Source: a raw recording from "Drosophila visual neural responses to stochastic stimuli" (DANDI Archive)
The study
The authors changed ion channel expression in single cell types of the fly's motion-detection circuit and asked how the timing of excitatory and inhibitory inputs relates to the speed tuning of motion detection. Mi1 neurons are excitatory medulla inputs to the direction-selective T4 cells, which respond to moving light edges.

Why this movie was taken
It is one of many recordings of neural responses to visual stimuli; this one is from a control female with no manipulation listed (Mi1_ArcLD), and other flies carry the sodium channel NaChBac in Mi1. Two-photon imaging (930 nm) of the optic lobe in a living fly; one grey panel shows ArcLight, a voltage indicator in Mi1 that dims slightly on depolarisation. The clip covers raw frames 1331-2110 of 8497, 4 averaged per frame, about 0.31 s apart, 0 to 59.69 s at the stated 13 Hz (a 3 Hz header entry is taken as an error). Stimulus content and timing in the clip are not stored. Frames appear already motion-corrected, so black margins and jumps may occur; 1 px smoothing, fixed contrast, gamma 0.8, enlarged 2x; orientation and scale unknown. Averaging may hide fast signals; stripes or uniform flicker are probably stray stimulus light.

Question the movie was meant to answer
Does ArcLight fluorescence in Mi1 neurons change over time during a visual-stimulus session, and if so where and how?

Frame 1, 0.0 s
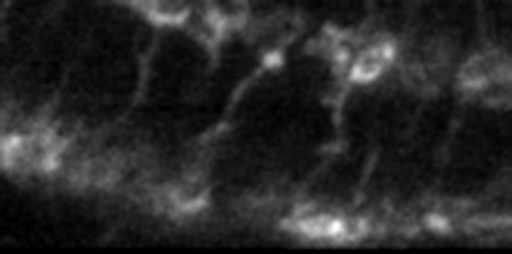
Mi1 neurons carry the "light got brighter" signal through the fly's medulla, one cell per visual column, and here their ArcLight-labelled membranes show two bands of arbors joined by thin, slanting neurites. From other work, Mi1 bears dendrites in layers M1 and M5 and sends its axon to M9 and M10 (PMC5991427). It receives glutamate from L1, which acts as an inhibitory signal in this circuit, so when light increases and L1 hyperpolarises, Mi1 is released and depolarises. That direct synapse is not the whole story: GABAergic inhibition also shapes Mi1's response, which survives loss of the glutamate receptor GluClα from Mi1 alone (PMC6845231). Mi1's cholinergic output in M10 probably excites T4 dendrites (PMC5435463), where its timing relative to inhibition matters for motion detection.

Faint neurites also continue from the band holding the ring-shaped arbor, away from the other band. That band is therefore probably M5, the middle layer; the other could be M1 or M9/10, as the orientation is unknown.

ArcLight dims on depolarisation, so an excited arbor should darken slightly and a hyperpolarised one brighten. This control fly should report Mi1's native voltage dynamics, without NaChBac adding a slow sodium current. Brightness here probably reflects membrane density, expression and focal depth, so one frame provides only the baseline.

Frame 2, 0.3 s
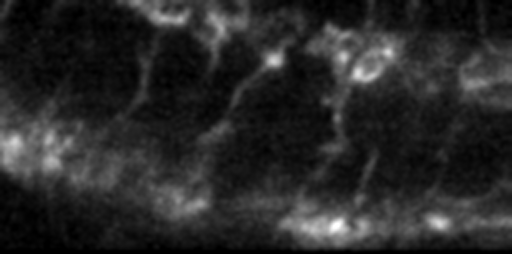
The Mi1 arbors show no clear voltage response over this third of a second; the tissue probably shifted slightly through the focal plane instead. One slender neurite now shows more of its course toward the opposite band, and a hazy cluster in that band separates into distinct swellings. A membrane potential change should scale ArcLight brightness along an arbor without redrawing its outline, whereas a small movement of the living brain, perhaps from breathing, muscle or gut activity, brings different pieces of the same cells into view. Real growth or retraction is an unlikely explanation at this speed.

The brightest arbors elsewhere change by only a few percent, no more than the usual scatter between frames, which argues against a large, synchronous depolarisation across the imaged columns. Smaller or brief responses could still be present. In other work Mi1's calcium response to a light step peaks and then settles to a lower plateau within about 2 s (PMC6845231); averaging could flatten a brief peak, while a plateau would appear as a small shift lasting many frames.

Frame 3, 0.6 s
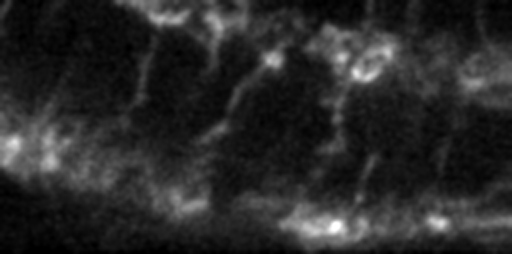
The Mi1 cells still show no voltage change that can be separated from movement, and this interval strengthens the case that the brain is shifting slightly through the focal plane. A slanting neurite loses its far stretch where it approaches the opposite band, while its nearer segment stays about as bright. In the band with the ring, the neighbouring arbor that is cut off by the edge of the imaged field changes from an open outline to a hazier, more compact patch.

Depolarisation would not be expected to erase only one end of such a short neurite: from other work, Mi1 signals are graded and should spread along it with modest loss, and ArcLight is expected to dim only slightly. The brightest arbors in both bands hold nearly steady, so there is still no sign of a shared response across columns. A small response in a single column could be hidden, because focus changes here probably exceed ArcLight's own signal.

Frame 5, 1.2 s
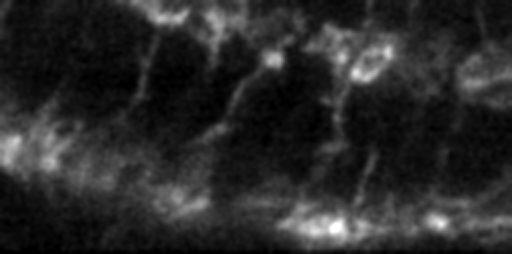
The Mi1 arbors return toward earlier views of themselves, which strengthens the reading that the brain is rocking through the focal plane rather than the cells changing voltage. The arbor at the field's edge, which had become a compact patch, opens into an outline again. The neighbouring ring-shaped arbor breaks into separate swellings midway and then closes again, while a faint neurite between the bands appears and is lost within the same interval. Membrane growth could not plausibly reverse this fast, and a voltage change should not rearrange an arbor's outline.

The ring's dark centre fits ArcLight's place in the membrane: the probe probably outlines a thicker process or a loop of fine branches cut across by the focal plane.

The brightest arbors in the opposite band gain roughly 7 to 12%. Brightening is the direction of hyperpolarisation, but it comes as outlines sharpen, the ring does not share it, and it only modestly exceeds the usual scatter between frames, so better focus is the likelier cause. Compact arbors remain better places than the thin, noisier neurites to look for Mi1's small, graded responses, though they too follow focus.

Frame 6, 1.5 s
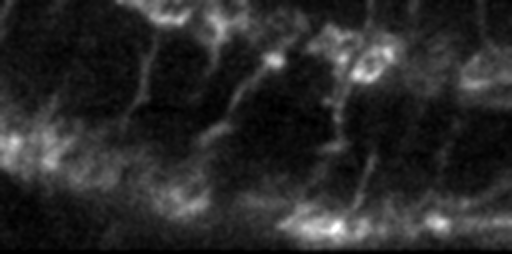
The Mi1 cells again show no voltage response that stands apart from the brain's small movements. In the cluster where the change is greatest, one elongated arbor resolves into a compact bright swelling above a dimmer one, and two swellings of its neighbour join into a forked arbor. Nearby, a slanting neurite from the opposite band regains part of its lower course. The arbor beside the ring keeps its open outline. Gains and losses so close together fit different slices of the same branches entering focus, whereas a shared depolarisation should dim these arbors together.

The brightest arbor farther along this band loses about a tenth of its peak brightness, and the compact arbor beside it loses several percent. Dimming is the direction expected for depolarisation, but these losses mostly undo the gain of the preceding half second, while the ring and the slanting neurite brighten. Rocking therefore explains them better; a voltage response would need to recur without a change in outline.

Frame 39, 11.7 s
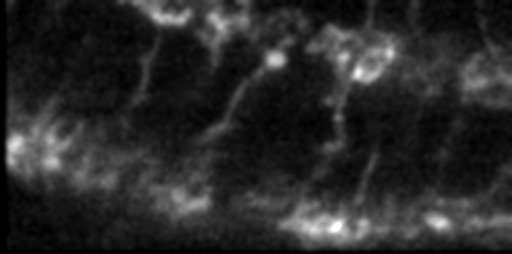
The Mi1 arbors dim together in both bands between about 6.5 and 9 s and then recover, the first change shared across columns, but the brain moving out of the focal plane explains it better than depolarisation. At its deepest, near 7.4 s, the whole view is about 12% dimmer and many bright arbors have lost 15 to 20%. The arbors blur at the same time, and the blank margin left by motion correction below the lower band widens and then narrows again. Depolarisation dims ArcLight but should neither smear branches nor displace the brain. A small response underneath cannot be excluded.

By 11.7 s the arrangement and brightness are nearly as before, so the episode has left no lasting, visible shift in resting potential, and marked bleaching is unlikely. A blank strip now lies beside the edge of the field next to the forked arbor, which shows finer, spread branches and a brighter outermost swelling. Brightening is the direction of hyperpolarisation, but the branches also change shape, so a new slice is more likely. Brief rocking continues: several neurites blur near 10.8 s and sharpen within about a third of a second.

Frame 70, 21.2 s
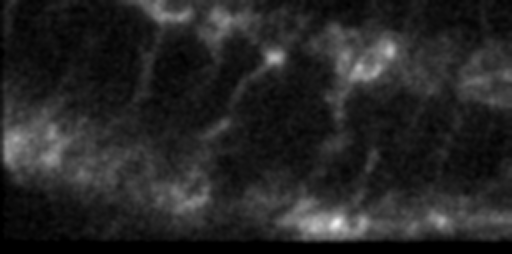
The Mi1 arbors dim together in both bands again, this time more deeply, and once more the brain moving out of the focal plane explains it better than depolarisation. A shallower episode comes first, about 6% around 15 s, with blur and partial recovery by about 17 s. The arbors are crisp at 20.0 s, then fade and blur within a second, reaching a loss of about 16% near 20.9 s; at 21.2 s recovery has just begun. As in the 7 s episode, the blank margin below the lower band widens each time, so displacement and dimming go together.

Dimming is the direction ArcLight takes when Mi1 depolarises, and a brighter screen could drive many columns at once. However, the loss is larger than the slight dimming expected and is uneven: slanting neurites and the compact arbors lose about a quarter, the ring only about 14%, and the forked arbor loses its separate swellings. Voltage should not smear branches in this way. Bleaching is unlikely to act so abruptly. A small, real depolarisation could be hidden underneath, and a return of brightness without sharper outlines would support one.

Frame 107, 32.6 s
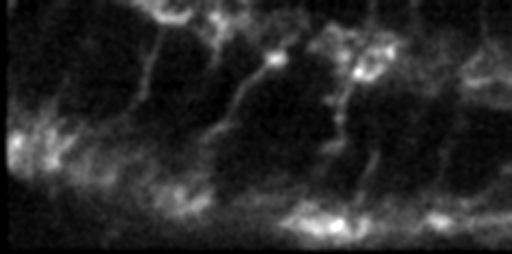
The Mi1 arbors regain their brightness and fine structure together within about two seconds, by roughly 23 s, which supports a return to focus as the cause and weakens the case for depolarisation at 21.2 s. At that point I said recovery without sharper outlines would favour voltage. Instead, the slanting neurite from the compact arbor becomes continuous again, the stalk below the ring shows small side swellings, and the forked arbor separates into its branches. The blank margin beneath the lower band narrows over the same seconds. The dimming was therefore neither bleaching nor lasting damage, although a small voltage component cannot be excluded.

No comparably deep episode follows up to 32.6 s. What continues is a faster sideways sway of the brain, roughly every 1.7 s, which briefly softens outlines, most clearly near 29.2 s. Its regularity suggests a rhythmic bodily movement, probably muscular, though the slow sampling could make a faster rhythm look like this. The brightest lower-band arbors stay within several percent of their usual level, so no sustained polarisation shared across columns is evident. Brief, local Mi1 responses remain possible but unresolved.

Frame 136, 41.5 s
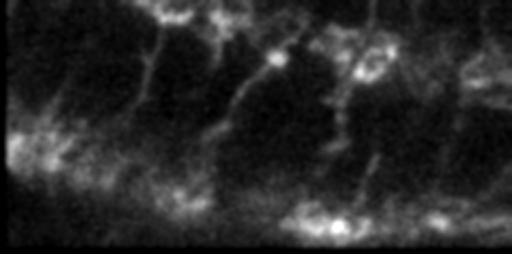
The Mi1 cells remain in much the same state nine seconds on, with no sustained, visible depolarisation or hyperpolarisation shared across columns. The ring-shaped arbor, the compact arbor with its slanting neurite and the brightest lower-band arbor keep nearly the same form and intensity. The tissue has therefore stayed close to its 32.6 s focal plane, and ArcLight shows no marked bleaching.

The sideways sway continues, and it moves brightness in opposite directions: at its extremes the compact arbor beside the ring tends to brighten while the compact arbor in the lower band tends to dim. Such a fixed pairing with position fits movement across unevenly labelled branches better than columns taking turns to polarise.

The lower compact arbor gives a useful test. It dims by roughly a tenth at 40.9 to 41.2 s and largely recovers by 41.5 s, a plausible duration for a brief Mi1 depolarisation. However, it also broadens and blurs by 41.2 s, when the brain is at a sideways extreme, so rocking is the likelier cause. Small responses to individual stimuli could still be hidden, and would be better sought by averaging over repeated presentations.

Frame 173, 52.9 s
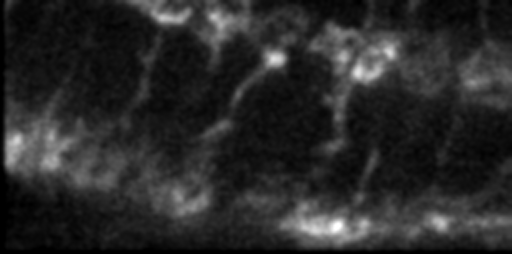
The Mi1 cells keep the same visible state after another eleven seconds, with no lasting shift in membrane voltage that ArcLight can reveal here. The ring-shaped arbor, the compact arbor with its slanting neurite and the brightest lower-band arbors match their earlier form and near-brightness, so the probe is still not bleaching markedly and the arbors remain intact.

A brief blur near 51 s interrupts this: the ring loses its clean outline, and the ring and the forked arbor dim by about a tenth before recovering by about 52 s. The brightest arbor changes less, and shape changes with brightness, so rocking again explains it better than depolarisation. At 52.9 s the forked arbor splits into two clusters with a dimmer gap, its thin process can be followed farther, and the bead on the stalk below the ring, distinct about a second earlier, blends into the shaft.

Steady brightness does not mean silent cells. If the stimulus was spatially random, as the dataset's title allows, neighbouring columns would be driven differently, so the lack of a sustained shared change is weak evidence against Mi1 responses. Each column's signal would need comparing with its own stimulus history.

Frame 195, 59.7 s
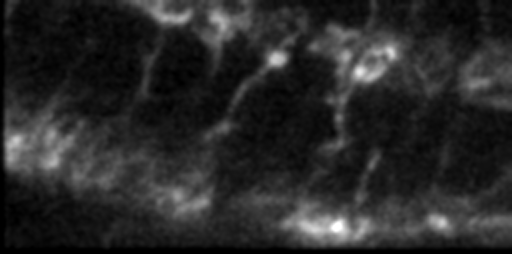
The Mi1 cells end the minute with no voltage change that can be told apart from brain movement. Near 58.8 s the ring-shaped arbor's dark centre partly fills in, the compact arbor's neurite softens and the forked arbor hazes. By 59.4 to 59.7 s most of these outlines sharpen again. Blurring and recovery together within about a second fit the brain rocking through the focal plane. The compact arbor dims by about a tenth as it blurs while the brightest lower-band arbor and the ring lose little, so its dimming need not be depolarisation.

The returning plane is slightly different: the stalk below the ring is slimmer with its bead distinct, a thin process continues beyond the compact arbor, and the forked arbor at the field's edge loses a little brightness and much of its thin process.

The brightest lower-band arbors remain bright, so neither marked bleaching nor a large, lasting shift in resting potential is apparent. Brief graded responses in single columns probably occur if stimuli were shown, but detecting them would require motion-checked traces aligned to stimulus timing.

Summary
Mi1 neurons signal light increases to T4 motion detectors. From other work, light relieves Mi1 of L1's glutamatergic inhibition, with GABAergic inhibition also shaping the response (PMC6845231); Mi1 depolarises and its cholinergic output probably excites T4 dendrites (PMC5435463). ArcLight in the Mi1 membrane should dim slightly when this happens.

Here the arbors formed two bands joined by slanting neurites and kept this arrangement for the whole minute. The band with the ring is probably M5, since neurites continue beyond it. From 0 to 1.5 s, neurites and arbors lost and regained parts as the brain rocked through the focal plane. Three times, near 7.4, 15 and 20.9 s, both bands dimmed and blurred together, by about 12, 6 and 16%, as the motion-correction margin below widened; after the last, brightness and fine structure returned by about 23 s. Briefer blurring came near 10.8, 29.2, 51 and 58.8 s. The brain also swayed sideways roughly every 1.7 s. The kymograph, at the border of the imaged field, follows that displacement: tissue mostly fills the line until about 9 s, is absent from about 22 to 39 s, then returns intermittently. It does not report voltage.

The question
This movie answers it only partly. ArcLight fluorescence does change, most strongly in both bands during the three early episodes. However, outlines and brain position changed with brightness, so movement explains these changes better than voltage. After 23 s arbors varied largely independently, and some rose while others fell with the sway. A shared dimming of 5% lasting a second would then usually, but not always, have stood out. The brightest lower-band arbor ends within about 2% of its starting level; its compact neighbour ends about 8% lower and the upper compact arbor about 9% higher. Opposite drifts suggest a changed focal plane, and argue against marked bleaching or a large, lasting shared shift in resting potential. The best single-arbor candidates, near 1.5 and 41.2 s, also coincided with movement. Without stimulus timing, and with four-frame averaging, small or brief Mi1 responses can be neither shown nor excluded.

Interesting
1. The brain moves on two timescales: a sideways sway about every 1.7 s, and slower excursions lasting two or more seconds that occurred only in the first 23 s. Rhythmic muscle or gut activity and postural change are possible causes. I am confident of the movement but not its source, and slow sampling could disguise a faster rhythm, such as the heartbeat. The unaveraged frames, with filming of the proboscis, legs and abdomen, would test this; a voltage-insensitive red membrane marker would separate movement from voltage.

2. One upper-band arbor repeatedly shows a dark centre, and ring-like profiles also appear in another control fly. It could be a thick process with membrane label around cytoplasm, or a loop of branches around another neuron. I am fairly sure the ring is real, but not which it is. A z-stack with cytosolic and membrane markers, or comparison with electron microscopy, would decide.

3. Lower-band arbors differ persistently in brightness. Expression, membrane density or depth probably explains this; different resting potentials are a weaker guess. A red marker in the same membranes and electrical recordings would separate these.

